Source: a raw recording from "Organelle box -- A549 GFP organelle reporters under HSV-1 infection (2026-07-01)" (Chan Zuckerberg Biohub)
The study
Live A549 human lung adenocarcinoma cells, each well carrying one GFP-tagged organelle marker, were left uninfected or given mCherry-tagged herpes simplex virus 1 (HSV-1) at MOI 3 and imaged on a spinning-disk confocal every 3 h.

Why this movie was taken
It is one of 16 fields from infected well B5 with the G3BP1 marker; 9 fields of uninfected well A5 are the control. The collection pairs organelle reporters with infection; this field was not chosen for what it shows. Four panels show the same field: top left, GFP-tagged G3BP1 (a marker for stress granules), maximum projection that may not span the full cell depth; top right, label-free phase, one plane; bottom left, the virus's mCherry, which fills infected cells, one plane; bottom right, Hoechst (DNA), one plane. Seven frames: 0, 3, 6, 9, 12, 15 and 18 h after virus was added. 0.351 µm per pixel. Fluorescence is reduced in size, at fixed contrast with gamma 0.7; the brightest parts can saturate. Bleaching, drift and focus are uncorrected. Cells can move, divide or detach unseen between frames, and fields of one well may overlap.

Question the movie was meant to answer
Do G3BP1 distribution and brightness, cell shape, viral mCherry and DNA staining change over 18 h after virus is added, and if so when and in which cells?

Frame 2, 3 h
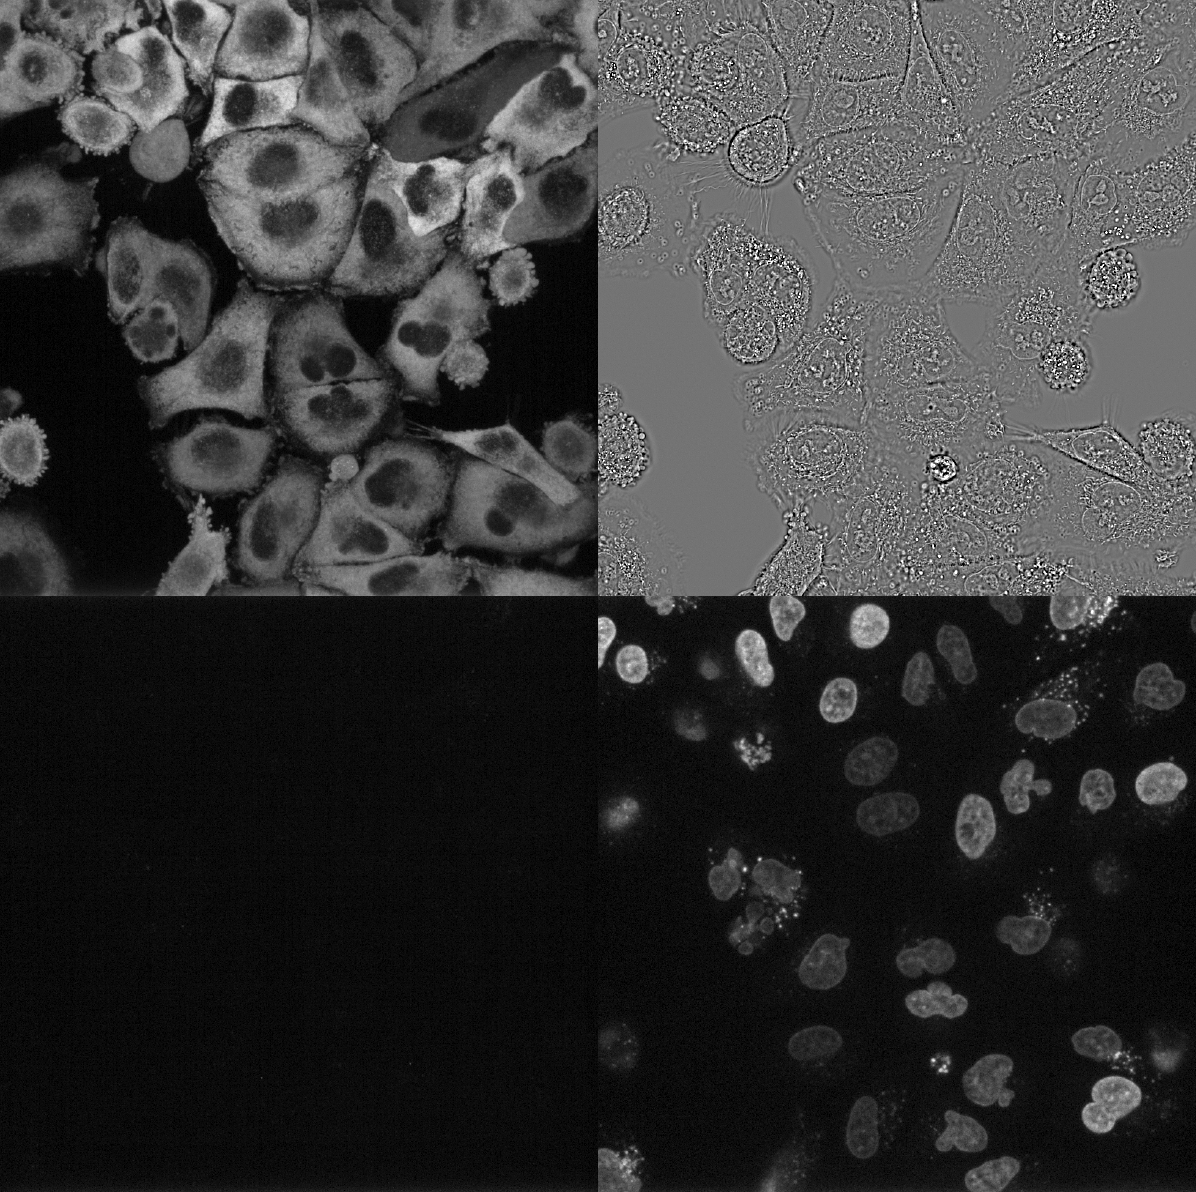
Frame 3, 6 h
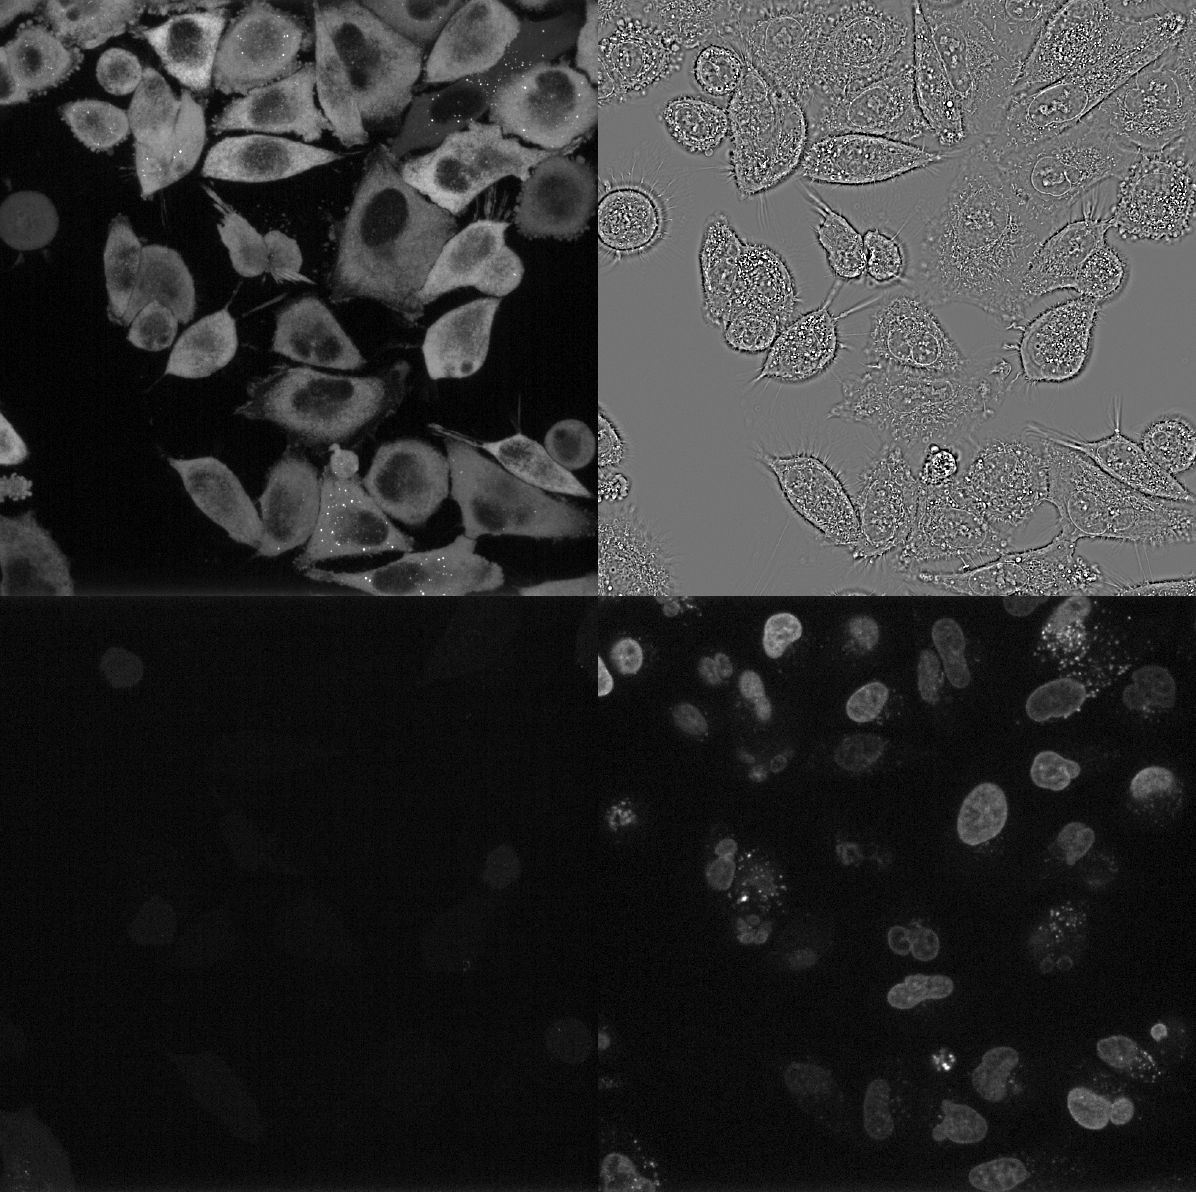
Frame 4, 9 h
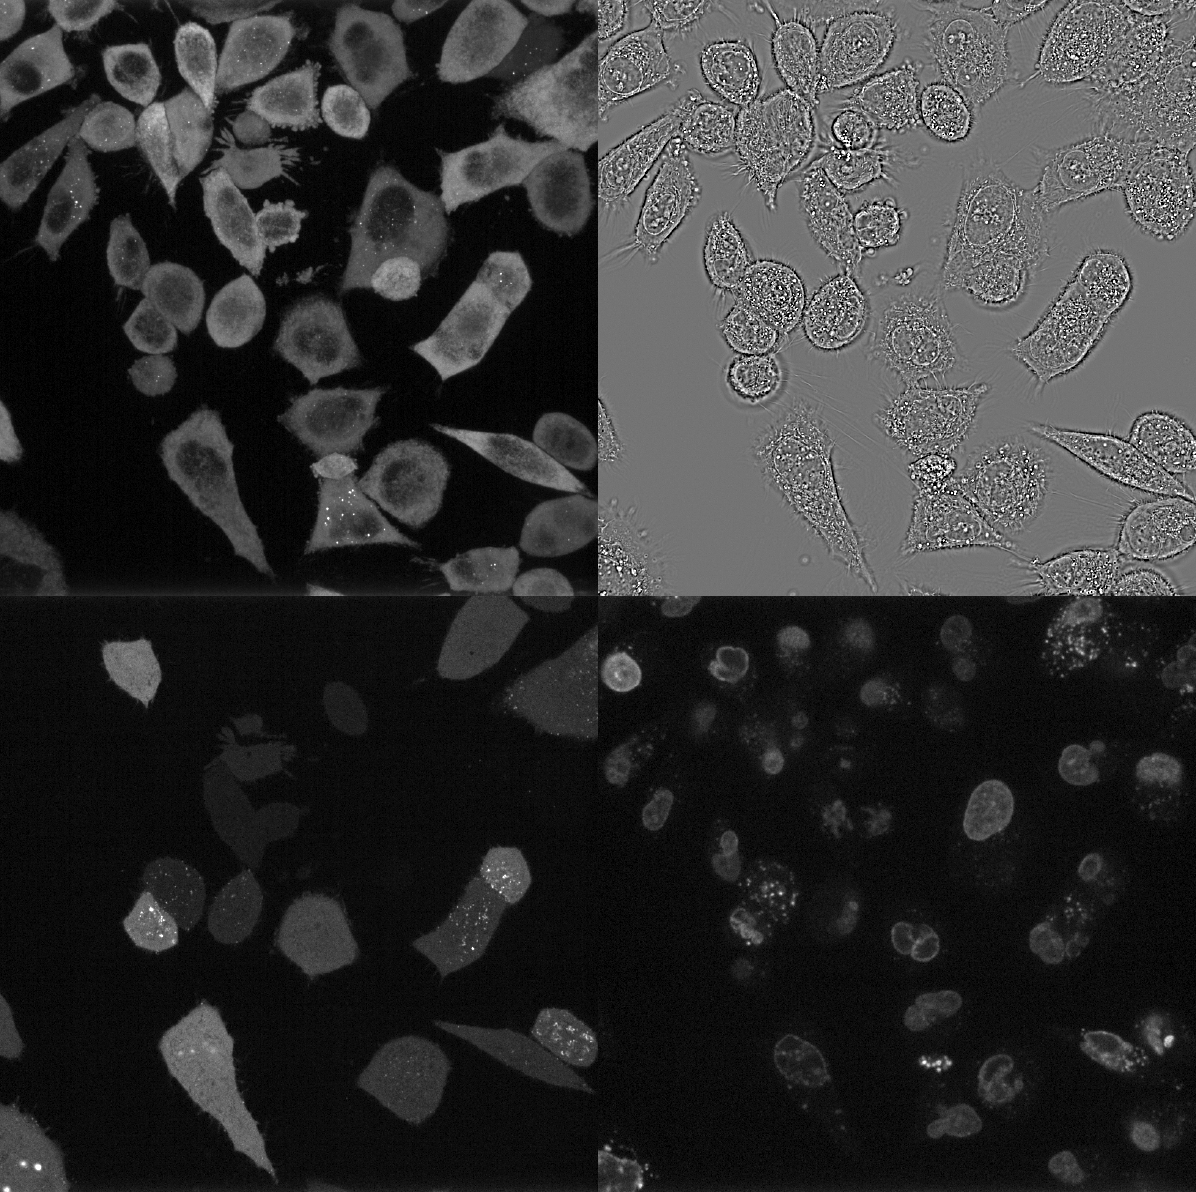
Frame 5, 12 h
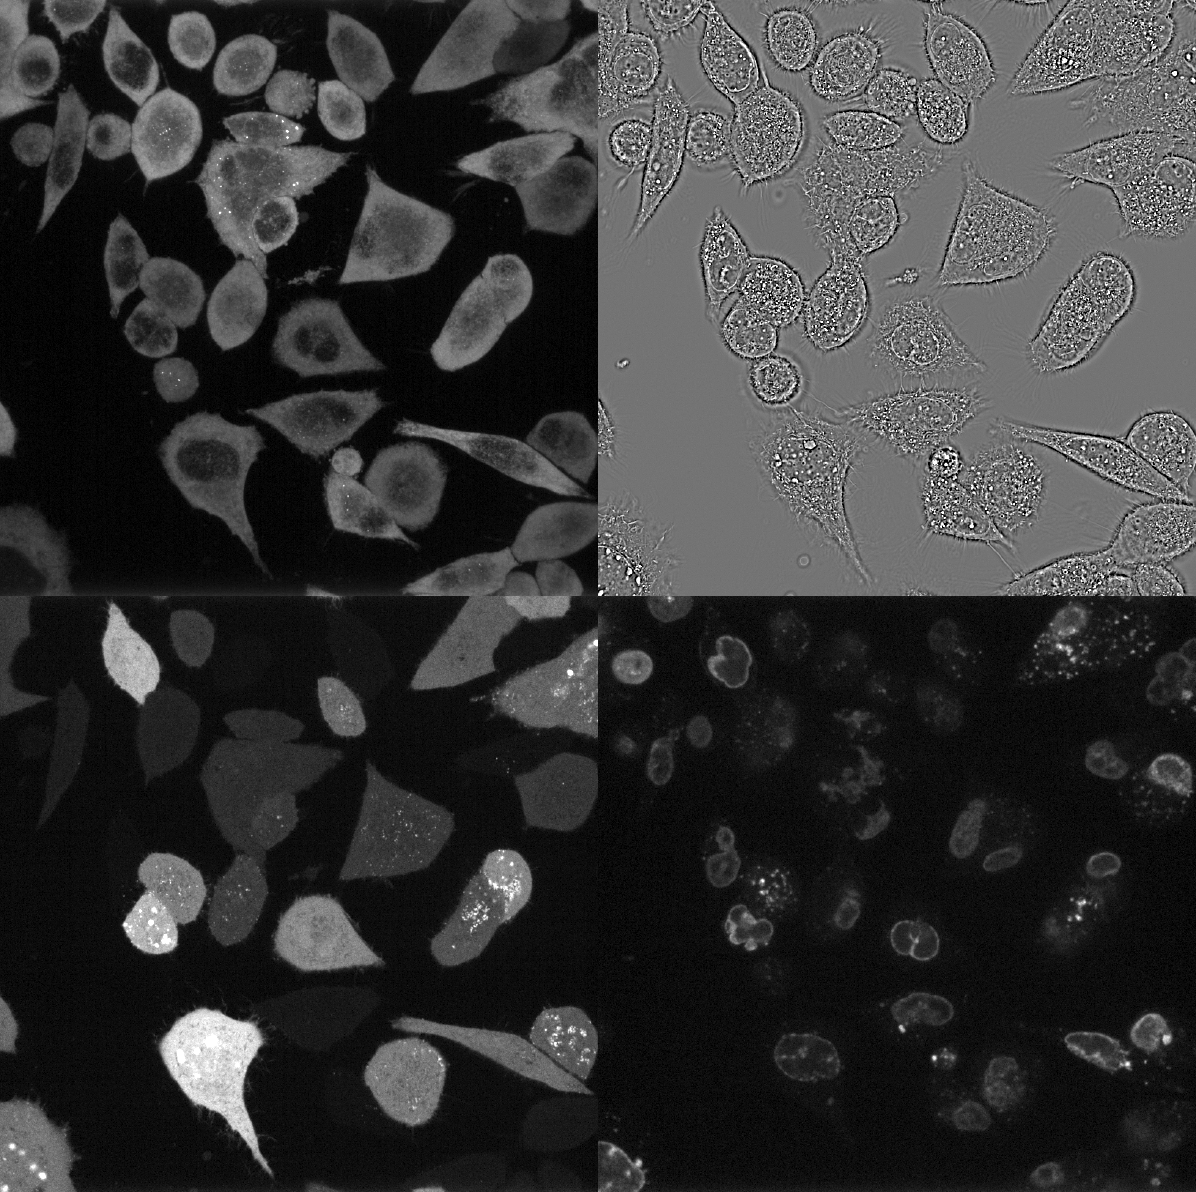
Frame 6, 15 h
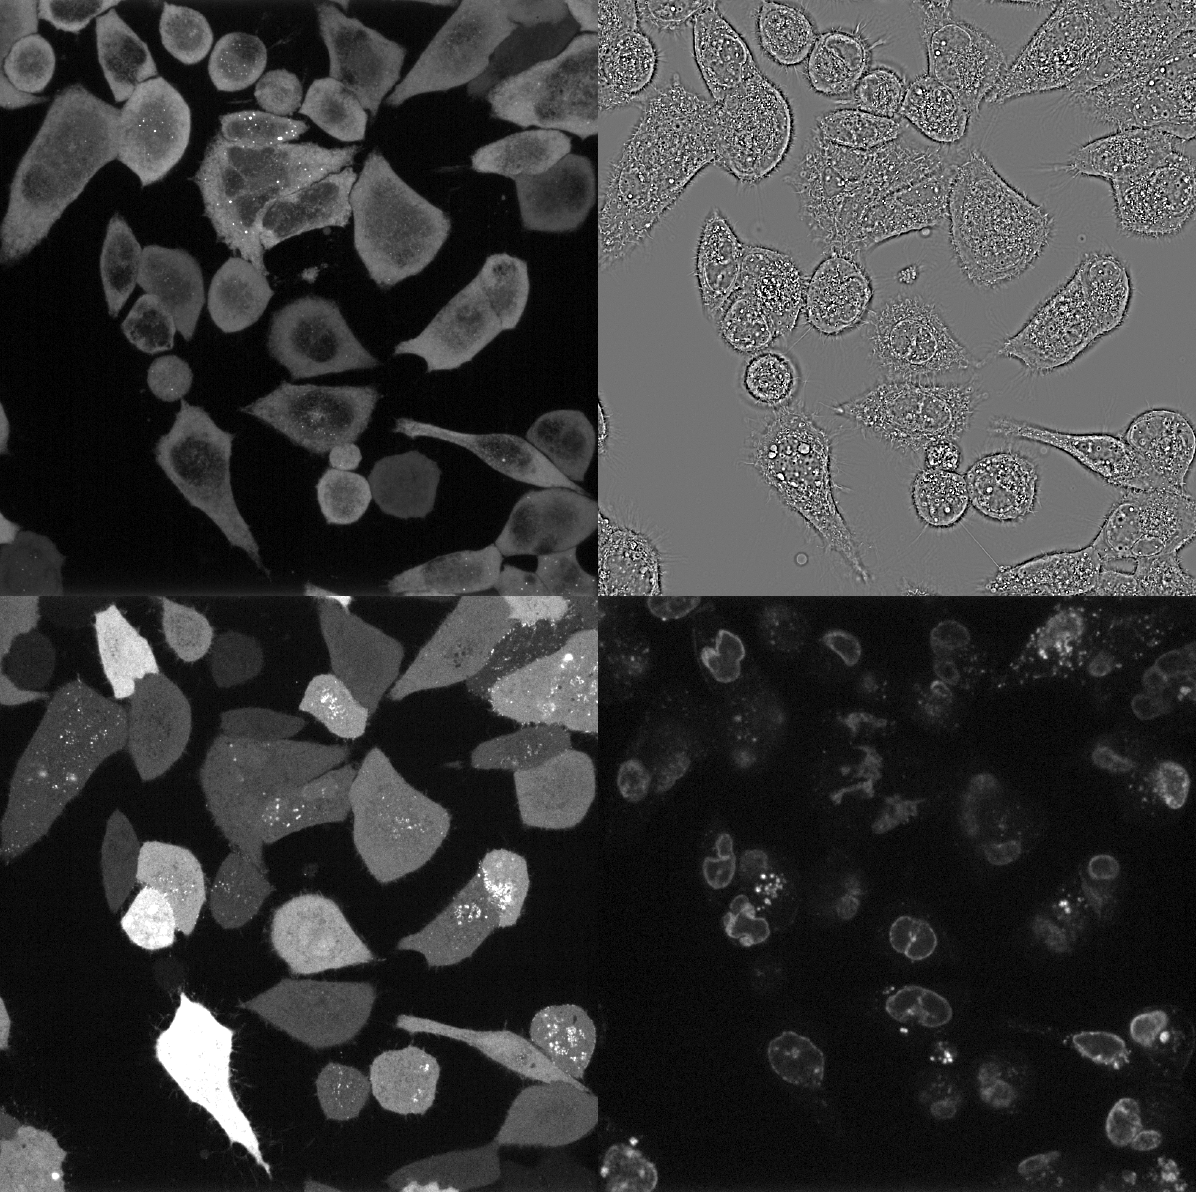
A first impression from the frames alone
G3BP1 granules come before detectable viral mCherry and are lost as it appears. Seen: at 6 h about six cells hold G3BP1 granules, all with background mCherry. The best-followed cell goes from about 20 granules (6 h) to about 15 (9 h), 4 (12 h, faint mCherry) and none (15 h, clearly positive and rounded). The upper granular cell and the left-edge spindle cell also lose theirs as they turn positive. Established: HSV-1 ICP34.5, Us11 and vhs counter the eIF2α-phosphorylation route to stress granules. Inference: a short window of sensing may be closed by viral proteins. Spontaneous recovery, rounding that hides granules, or a bystander response before secondary infection would look the same at 3 h sampling.

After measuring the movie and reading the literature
Some infected cells lose G3BP1 granules near virus signal
In one well of lung cells given herpes simplex virus, 8 of 12 hand-picked cell regions that had bright G3BP1 dots before their red virus signal had lost essentially all of them once it was raised, while 4 kept some, and the cause was not tested.

HSV-1 is known to oppose the stress pathway that gathers G3BP1 into granules, and a review says granules do not accumulate after strains F and KOS. Here the question was whether granules precede the viral reporter and go as it appears.

The cause cannot be tested in these data, and control cells were not tracked. The comparison at 6 h also comes out against a general claim: 5 of 114 mCherry-negative infected objects and 2 of 71 uninfected objects had at least five clear granules. Most cells therefore turned red with no granules caught at 3 h sampling.

What is seen is narrower. Thirteen regions were picked because they were granular while mCherry-negative, so part of the order is built in. Twelve later turned positive: 8 lost essentially all granules and 4 kept some. The best cell went from 16 at 6 h to 11, 2, 0 and 0 at 18 h, with mCherry at background until 9 h and strong from 15 h. It flattened again without granules, so rounding did not hide them. The thirteenth region stayed granular and negative to 18 h, and one B5_5 cell gained granules only after turning red. Two of the first reader's cells show granules at 9 h, not 6 h.

Pooled over four fields of one well, five-granule objects were 5 of 67 negative, 0 of 55 positive and 0 of 86 uninfected at 9 h, and 4 of 19, 4 of 89 and 1 of 100 at 12 h. A three-granule cut removes the negative-positive contrast at 9 h (11 of 67 against 7 of 55), and late positive objects are granular about as often as controls. In the main movie, bright cytoplasm is spot-poor at 9 h but not at 18 h.

The mechanism is open. In 6 of 12 regions at least half the granules had gone before mCherry exceeded +3. Viral proteins acting before the reporter is visible could do that; so could recovery from translation arrest that itself releases the reporter, or ordinary turnover in selected cells. Foci might be RNase L bodies, which A549 make after dsRNA, paracrine granules, or stress after division-like rounding, seen in B5_9. Single-plane mCherry could miss weak signal, and projected GFP could miss or superimpose foci.

The record has no paper. The nearest work I opened is the review PMC4810271; what remains is live timing in single cells, provisional because PMC6052315 could not be opened. Unselected cells followed from 3 h in both wells, at ten-minute intervals with an immediate-early marker and eIF2α-P, would decide it.

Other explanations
Not mutually exclusive.
1. Translation arrest in granular cells delays mCherry; recovery dissolves granules and releases reporter. For: half-loss before mCherry exceeds +3 in 6 of 12. Against: G keeps granules without mCherry and K, L, M turn positive while still granular. Untested. About 25%.
2. Spontaneous turnover plus selection. For: regions were chosen for having granules while negative, so later counts would fall on average; control cells were not tracked. Against: 5-granule excess over controls at 9 and 12 h; N and P show that granules can persist in other cells. About 30%.
3. Bystander or later-infected cells. For: paracrine G3BP1 granules are published for calicivirus; G is never positive. Against: 12 of 13 tracked regions turn positive. mCherry-negative cannot be equated with uninfected or infected. About 20%.
4. Division- or retraction-linked stress. For: K, L and M appear granular after division-like rounding at 9 h; infected cells retract generally by 6 h. Against: A and C had not visibly divided. About 20%.
5. RNase L bodies rather than stress granules. For: wild-type A549 make small punctate G3BP1 foci after dsRNA. No test. About 35% as to identity.
6. Projection or rounding hides granules. Against: A re-flattens without them; I stays round before and after loss. Cannot be excluded for H or J, which round up. Under 10% as the whole explanation.

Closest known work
Nearest opened: PMC4810271 (passages; review). It says granules do not accumulate after HSV-1 F and KOS, that spontaneous granules form late with vhs-defective HSV-1, and that Us11, vhs, gB and ICP34.5 counter eIF2α phosphorylation. Same: HSV opposes granules. Left as new: live, cell-by-cell order of G3BP1 granules and reporter in a minority of cells, with a virus of unstated strain.
PMC6821131 (passages): vhs-null mutants trigger PKR and stress granules; not live single-cell timing.
PMC12011305 (passages): HSV-1 hyperactivates PKR without ADAR1, including A549, with temporary activation when ADAR1 is present; no granule timing in the passages seen.
PMC7008361 (passages): wild-type A549 make G3BP1-positive RNase L bodies after poly(I:C); no HSV-1.
PMC8976915 (passages): paracrine granules in calicivirus bystander cells.
PMC6570482 (passages): HSV-1 cell-to-cell variability, antiviral signalling in rare abortive cells; no granules in the passages seen.
PMC5671993 (abstract only): HSV-1 onset varies by more than 3 h between cells.
PMC11998503 (abstract only): pseudorabies IE180 inhibits stress granules.
PMC6052315 (Burgess and Mohr 2018, HSV-1 VHS and stress granules; listed): could not be opened, so novelty is provisional.

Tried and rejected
Whole-field spot counts: no separation of infected from control, dominated by ruffles and perinuclear texture. Four-spot per-object rule: 9 h 15 of 67 negative v 2 of 55 positive (p 0.003), but 12 of 86 controls; 12 h 5 of 19 v 6 of 89, controls 11 of 100; 15 h 0 of 3 v 12 of 92; not specific. Smooth-cytoplasm rule: three-spot cut p 0.62 at 9 h and 0.006 at 12 h; five-spot cut p 0.063 and 0.031. At 0 h, before any effect, the three-spot rule already called 11 of 119 infected-well and 2 of 63 control objects, which shows its false-positive level. Rounding as the sole cause was rejected for A and I only. Tracking control cells, tracking unselected cells from 3 h and tracking B5_13 were not done.
Processing: GFP is a maximum projection that may miss depth, and could superimpose bright matter from other planes or lose granules in tall round cells. mCherry is one plane, so weak signal in a tall or out-of-plane cell could read as background. Three-hour frames can miss short granule episodes and hide which change came first. Gamma was inverted before measurement; spatial reduction blurs small foci. These cannot easily create granules that are gone again when flat cell A re-spreads, but could alter counts and apparent order elsewhere.

